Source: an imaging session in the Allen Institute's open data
# An input that is loud at rest and selective when the mouse is active

On a dendrite in the visual cortex of this mouse sits an input that behaves like none of the 37 others recorded with it. When the animal settles down, the input grows over several minutes until it is three to four times as bright, and it flashes in bursts under almost anything on the screen. When the animal begins to run in earnest, it dims again, and it stays dim in the pauses between runs. Against that low background one stimulus stands out: its preferred grating, when that grating has become rare.

The other inputs tell a second story. A full-screen grating barely changes their average signal. It turns some up and others down, and the total is lowest just after the grating ends. On these dendrites, seeing mostly changes which inputs are active.

## The dendrites and the experiment

A cortical pyramidal neuron collects thousands of excitatory synapses, from its neighbours, the thalamus and distant cortex. Its spikes show the result of combining them but hide the ingredients. Fast imaging along dendrites can show the ingredients one at a time.

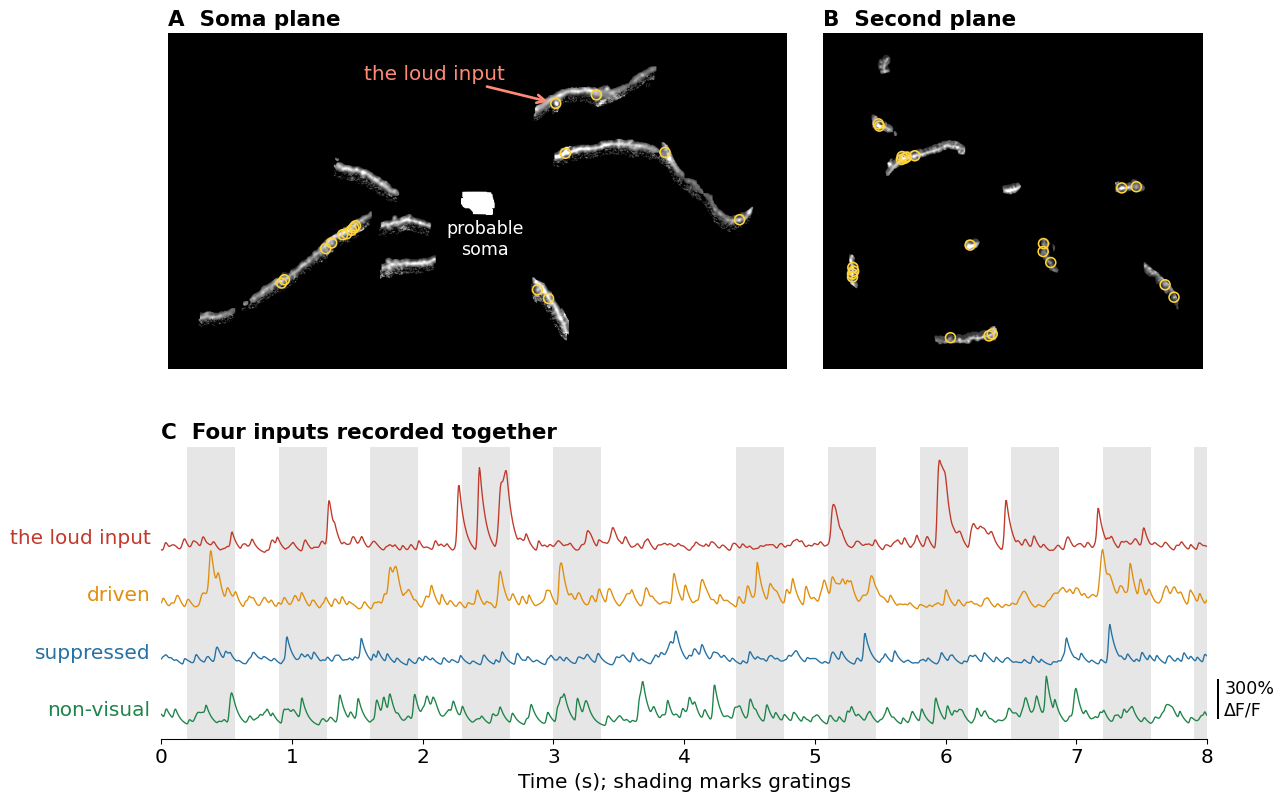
The animal was a ten-month-old wild-type female, head-fixed on a wheel, with no recorded task or reward. A SLAP2 two-photon microscope followed strips of dendrite in two planes, 200 times a second for 66 minutes. The injection coordinates and the visual responses point to left primary visual cortex. In one plane, called the soma plane here, dendrites spread around a bright patch that is probably a cell body (A). The second plane holds scattered segments, possibly apical branches (B). Twelve segments carried 38 active spots, 16 in the soma plane and 22 in the second.

The records name neither the sensor nor the imaging depth. The spots give local flashes 40–50 ms wide that typically approach three times resting brightness (C; ΔF/F is the change relative to that resting level). This fits a glutamate sensor of the iGluSnFR family, which reports release at single synapses (Nature Methods 2023, PMC10250197). I therefore call the spots inputs. They may all belong to one neuron, but that is unverified, and its output was not measured.

Drifting gratings appeared every 0.7 s and lasted about 0.37 s. In three mixed blocks, 15 directions and a blank came equally often. Between these were two 18-minute blocks in which one grating, first 0° and later 90°, filled 94% of the slots. Two other directions and an omission each took 2%. Small patches then mapped receptive fields. The mouse ran about a quarter of the time.

## One input follows minutes of rest

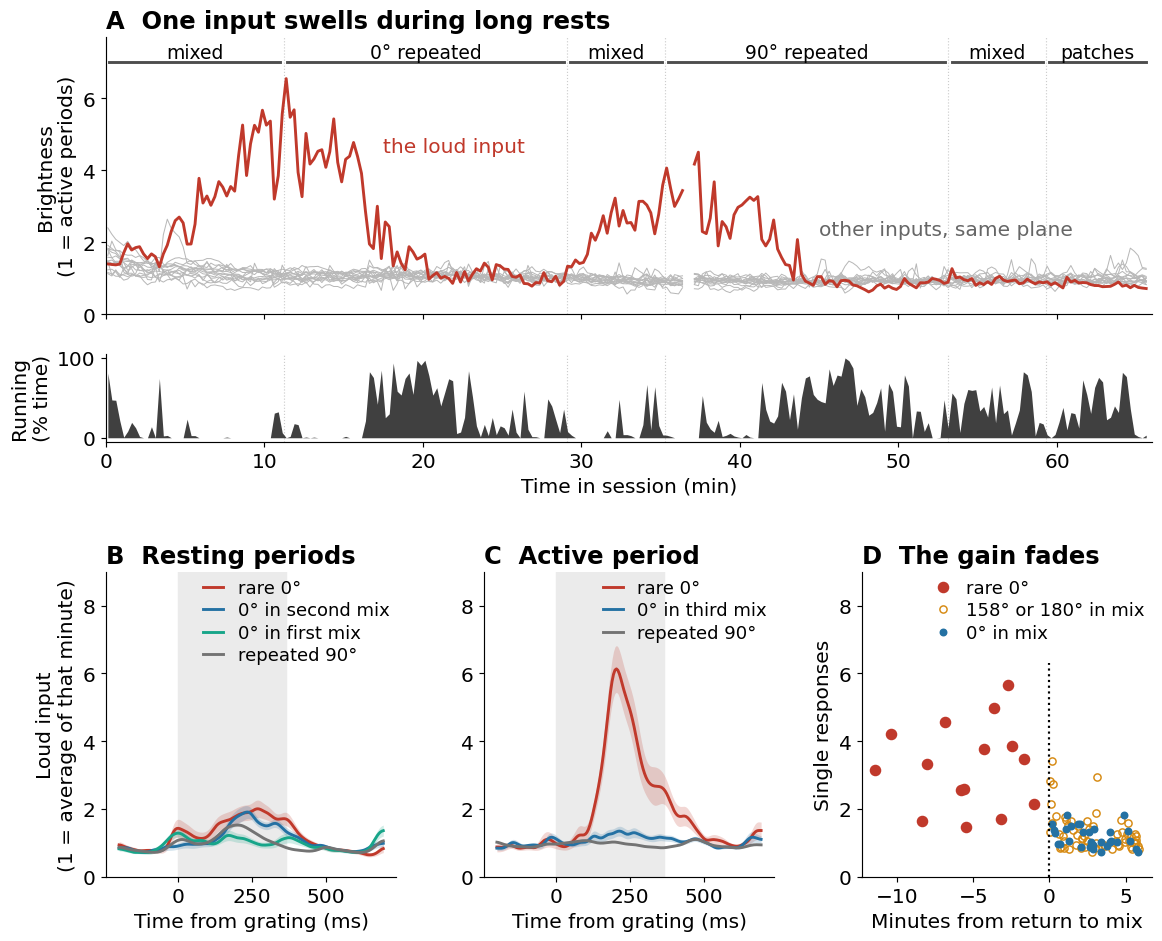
The input with the largest fluctuations, which I call the loud input, lies in the soma plane and prefers orientations near 0°. It sits just off the shaft, and could be a spine or a passing labelled axon. It swelled twice, each time during a long rest (A). Across two ten-minute rests, when the mouse ran 6% of the time, it was 3.6 times as bright as across two active periods, when she ran 43% of the time. For the other 37 inputs the same ratio lay between 0.80 and 1.27. Its sharp flashes came about 1.9 times a second in both rests, against 0.7 and 0.35 in the active periods, when it was still busier than most inputs.

Movement itself explains little of this. The start of a single run dimmed the input by only 14%, and the ratio was still 3.8 when only motionless moments were compared. Recent history predicted it better. Brightness correlated at −0.44 with running at that moment, at −0.88 with running over roughly the previous six minutes (the span that fitted best), and at only −0.20 with running still to come.

The stimulus schedule is a real rival, since both rises began in mixed blocks and both falls came in repeating blocks. Before the second rise, the input stayed dim through six minutes in which the mouse ran only 16% of the time, and it climbed as the mix returned. But each fall began with a spell of running, five or six minutes into an unchanging stimulus. The third mixed block, when the mouse was active, brought no rise. Bleaching cannot explain a signal that comes back. A shift of focus is unlikely too, because another input on the same branch held steady, and the highest peaks grew only about 1.5-fold while the troughs grew three- to fourfold.

The likeliest cause is a slow change in arousal acting on the presynaptic cell or its terminal. Arousal is known to raise firing in most relay cells of the visual thalamus (Cerebral Cortex Communications 2021, PMC8152899), so this input runs against the usual direction. My guess is a cortical cell that bursts in drowsiness, or a terminal whose release is held down by a neuromodulator. No pupil record is available, and the evidence is two cycles at one spot.

## In the active mouse, that input answers the rare grating

During the active period, a rare 0° grating among repeated 90° gratings drove the loud input to 3.3 times its average for that minute, with a brief peak near 200 ms (C). The identical grating in the following mixed block gave 1.2 times, and the repeated 90° gave 1.0. All 15 rare presentations exceeded 95% of the responses to the repeated grating. The ten that came while the mouse was not running still gave 2.8.

During rest the rare grating stood out far less, at 1.6 (B). In absolute brightness it added about as much in either state, so it stood out in the active mouse mainly because the background had fallen. Whether rest also removes the advantage of rarity is unclear. The same grating gave 1.4 in the mixed block just before, no reliable difference. But it gave only 1.05 during the rest in the first mixed block, when the input showed no orientation preference at all.

A response to a rare stimulus that exceeds the response in a mix is usually called deviance detection. In mouse visual cortex it has been reported in layers 2 and 3 at 150–230 ms (bioRxiv 2023, PMC10153128), and it is often read as a prediction error. Three observations here allow a plainer account.

First, rarity was not enough: a rare 90° grating, far from the preferred orientation, did almost nothing (1.1). Second, an equally rare 45° grating worked among 90° repeats (1.6) but failed among repeats of the input's preferred 0° (1.0). Third, some enhancement outlived the repeating sequence (D). In the first 30 s of the next mixed block, ten gratings at or near the preferred orientation gave 2.0, before such responses settled to 1.2.

All three fit slow adaptation. Preferred gratings come every few seconds in the mix and would keep this pathway depressed, whereas a long run of 90° would let it recover. But an error signal tuned to orientation remains possible. The largest responses in the new mix were to directions unseen for 18 minutes, which could themselves be surprising, while three presentations of 0° gave only 1.4. Nor did the interval since the previous rare grating predict the response within the active period. State is also confounded with time in the block, since the active part came second.

The effect was exceptional. None of the other 37 inputs reliably preferred any rare grating to the same grating in the mix, although 30 presentations each could hide small effects. Their average gain was 2 points of ΔF/F or less. If this neuron signals rare events, the message may arrive through a few strong inputs.

## A grating exchanges one set of inputs for another

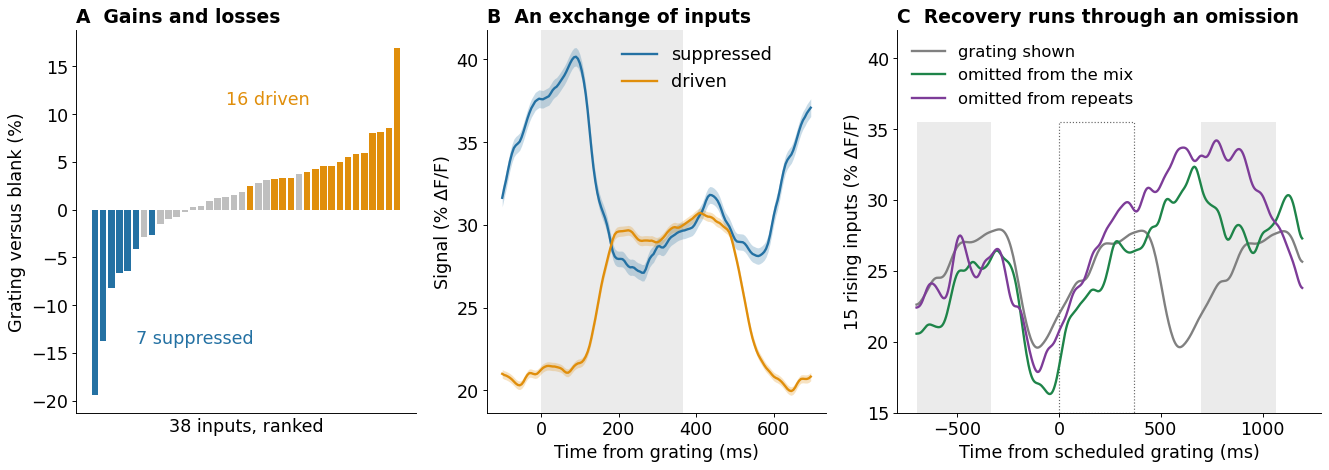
Averaged over directions and compared with a blank, gratings drove 16 inputs and suppressed 7 (A). Driven inputs brightened by a median of 5%, and at most 17%. Suppressed inputs dimmed by 3–19%. These percentages include the sensor's resting glow, so they understate changes in release. At the most suppressed input, large flashes fell from 1.4 a second on a blank screen to 0.2 during gratings.

The losses cancelled about 70% of the gains. Average brightness over all 38 inputs rose by only 0.8%, and the average rate of large flashes was 0.22 per input per second with or without a grating. All 23 inputs kept the sign of their response when the mouse was still.

Suppression was no late afterthought (B). It was half complete 135 ms after the stimulus command, and excitation at 148 ms. Both times include an unmeasured display delay, and individual inputs overlapped.

If these are glutamate signals, suppression means that excitation was withdrawn upstream. The likely cause is that a full-screen grating recruits fast inhibition, including surround suppression, which silences some spontaneously active presynaptic cells while others fire. A near-constant average does not imply a silent neuron, because synapses differ in strength and position. The sample also favours inputs active enough to be detected.

## Omissions uncover a slow recovery

When a grating was left out, 16 inputs grew brighter than they had been in the ordinary gap between gratings, by a median of 9% and up to 38%. Three grew dimmer. Late in an omission the average input was at least as bright as during a grating: 31% ΔF/F, against 30% during gratings and 25% in the gap.

This resembles a response to the missing stimulus, but its timing argues otherwise (C, which leaves out the loud input). These inputs reached a trough about 230 ms after the previous grating ended. They were already climbing before the next was due, and they continued for about three quarters of a second with no distinct peak at the missed onset. The climb was the same size, 13 points of ΔF/F, whether the omission interrupted identical gratings or an unpredictable mix.

The simplest mechanism is recovery from inhibition or adaptation left by the last grating. The usual one-third-second gap is too short for that recovery, so the gap is a depressed state and a poor measure of rest. Spiking in mouse visual cortex likewise ramps through omitted images without interruption (Science Advances 2025, PMC12094227). Here a similar ramp is present in what a dendrite receives.

Because the rhythm never varied, anticipation of the next grating cannot be excluded. The loud input was again the exception. In active periods it rose to 1.7 times its average late in omissions from repeats of its preferred 0°, reached 1.2 among 90° repeats, and stayed near 1.0 in the mix. That could be a rebound from repeated drive or a true response to the missing grating.

## Some visual inputs mark the start of a run

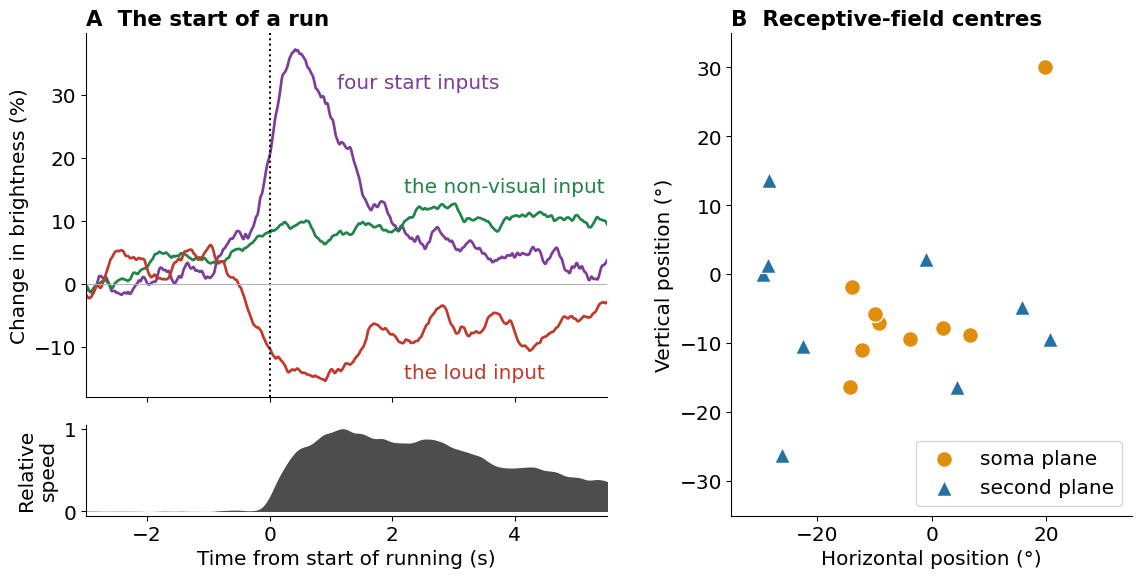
Across 66 starts of running, 17 inputs brightened in the first second and 3 dimmed. Four stood out, with rises of 19–45%, and each rose on at least 86% of the starts (A). They marked the transition more than the speed. Their average rise was 32% in the first second and 8% in the third, when the wheel was turning faster. All four lay in the second plane, on three branches, and all four also carried visual signals. The planes were not sharply divided, however: one soma-plane input rose by about 15%, less reliably, and smaller rises occurred in both.

Brain motion is the obvious worry and may account for some small changes. But two of the four showed a fivefold increase in discrete flashes, and a spot directly beside one of them did not brighten. The likely source is a brief arousal or motor signal already mixed into visually responsive cells. An eye movement at the start of a run could also sweep the image across their receptive fields.

Only one of the 38 inputs showed no detectable visual influence: no modulation by gratings, no tuning and no receptive field. It brightened by about 10% during running and stayed up for seconds. It may carry a pure state signal, though its large flashes did not become more frequent, so motion is harder to exclude here.

## Orientations are mixed, and the second plane may see more widely

Thirty-one inputs distinguished grating directions. Their preferred orientations covered the whole range with no common bias, and their tuning was moderately stable between the first and last mixed blocks, about 50 minutes apart (median correlation 0.50). Any sharp preference of the receiving cell would have to come from unequal synaptic weights, dendritic integration or inputs not sampled.

Position looked more orderly. Twenty-six inputs responded differently to patches in different places, and 18 had a centre that repeated within 15° across separate halves of the trials (B). In the soma plane, eight of nine centres lay within 16° of a common point. In the second plane, all nine lay 13–30° from that point, on both sides of it and several at the edge of the mapped area. Two centres were typically 13° apart in the soma plane and 28° apart in the second.

This is suggestive only (p = 0.07). Several soma-plane inputs share a branch, one lay 48° away from the rest, and the second plane could hold branches of other cells. Still, it is the expected arrangement if the second plane is apical. In layer 5 neurons, apical tufts are engaged by stimuli outside the cell's receptive field and by feedback from a higher visual area (Nature 2023, PMC10244179). My guess is that the second plane gathers context from the visual surroundings, while the branches near the soma mostly sample one place.

## Inputs are nearly independent, with or without a grating

The session has no long stimulus-free period, but its one-second blanks offer a glimpse. Inputs that flashed often during gratings also flashed often during blanks (rank correlation 0.91). Activity was unequal: the median input gave one large flash every ten seconds, and the busiest eight gave 59% of all large flashes. Differences in detectability contribute to both figures.

Inputs were close to independent from trial to trial. Their fluctuations correlated at 0.04 between branches and 0.07 between separated spots on one branch. Immediate neighbours reached 0.21, but they share light and spilled transmitter, so this is weak evidence for clustering.

The faint coupling between branches was nonetheless structured. Pairs that fluctuated together during gratings tended to do so during blanks: the two patterns correlated at 0.52, and at 0.50 in the still mouse. Most of this came from two or three fluctuations shared among many inputs, and little from private pairings. Similar direction tuning did not predict coupling during blanks at all (0.00). Shared sensitivity to brain state is the probable link, with residual motion a possible contributor.

## What these dendrites receive

In this one mouse, the inputs to a few dendrites work on very different clocks. They trade places about 150 ms into a grating, recover over a second, mark the start of a run for a second or two, and in one case follow the last several minutes of behaviour. That last input shows why pooling can mislead. Watched only at rest, it would pass for a noisy, weakly tuned synapse. Watched only in the active animal, it would pass for a dedicated detector of surprise.

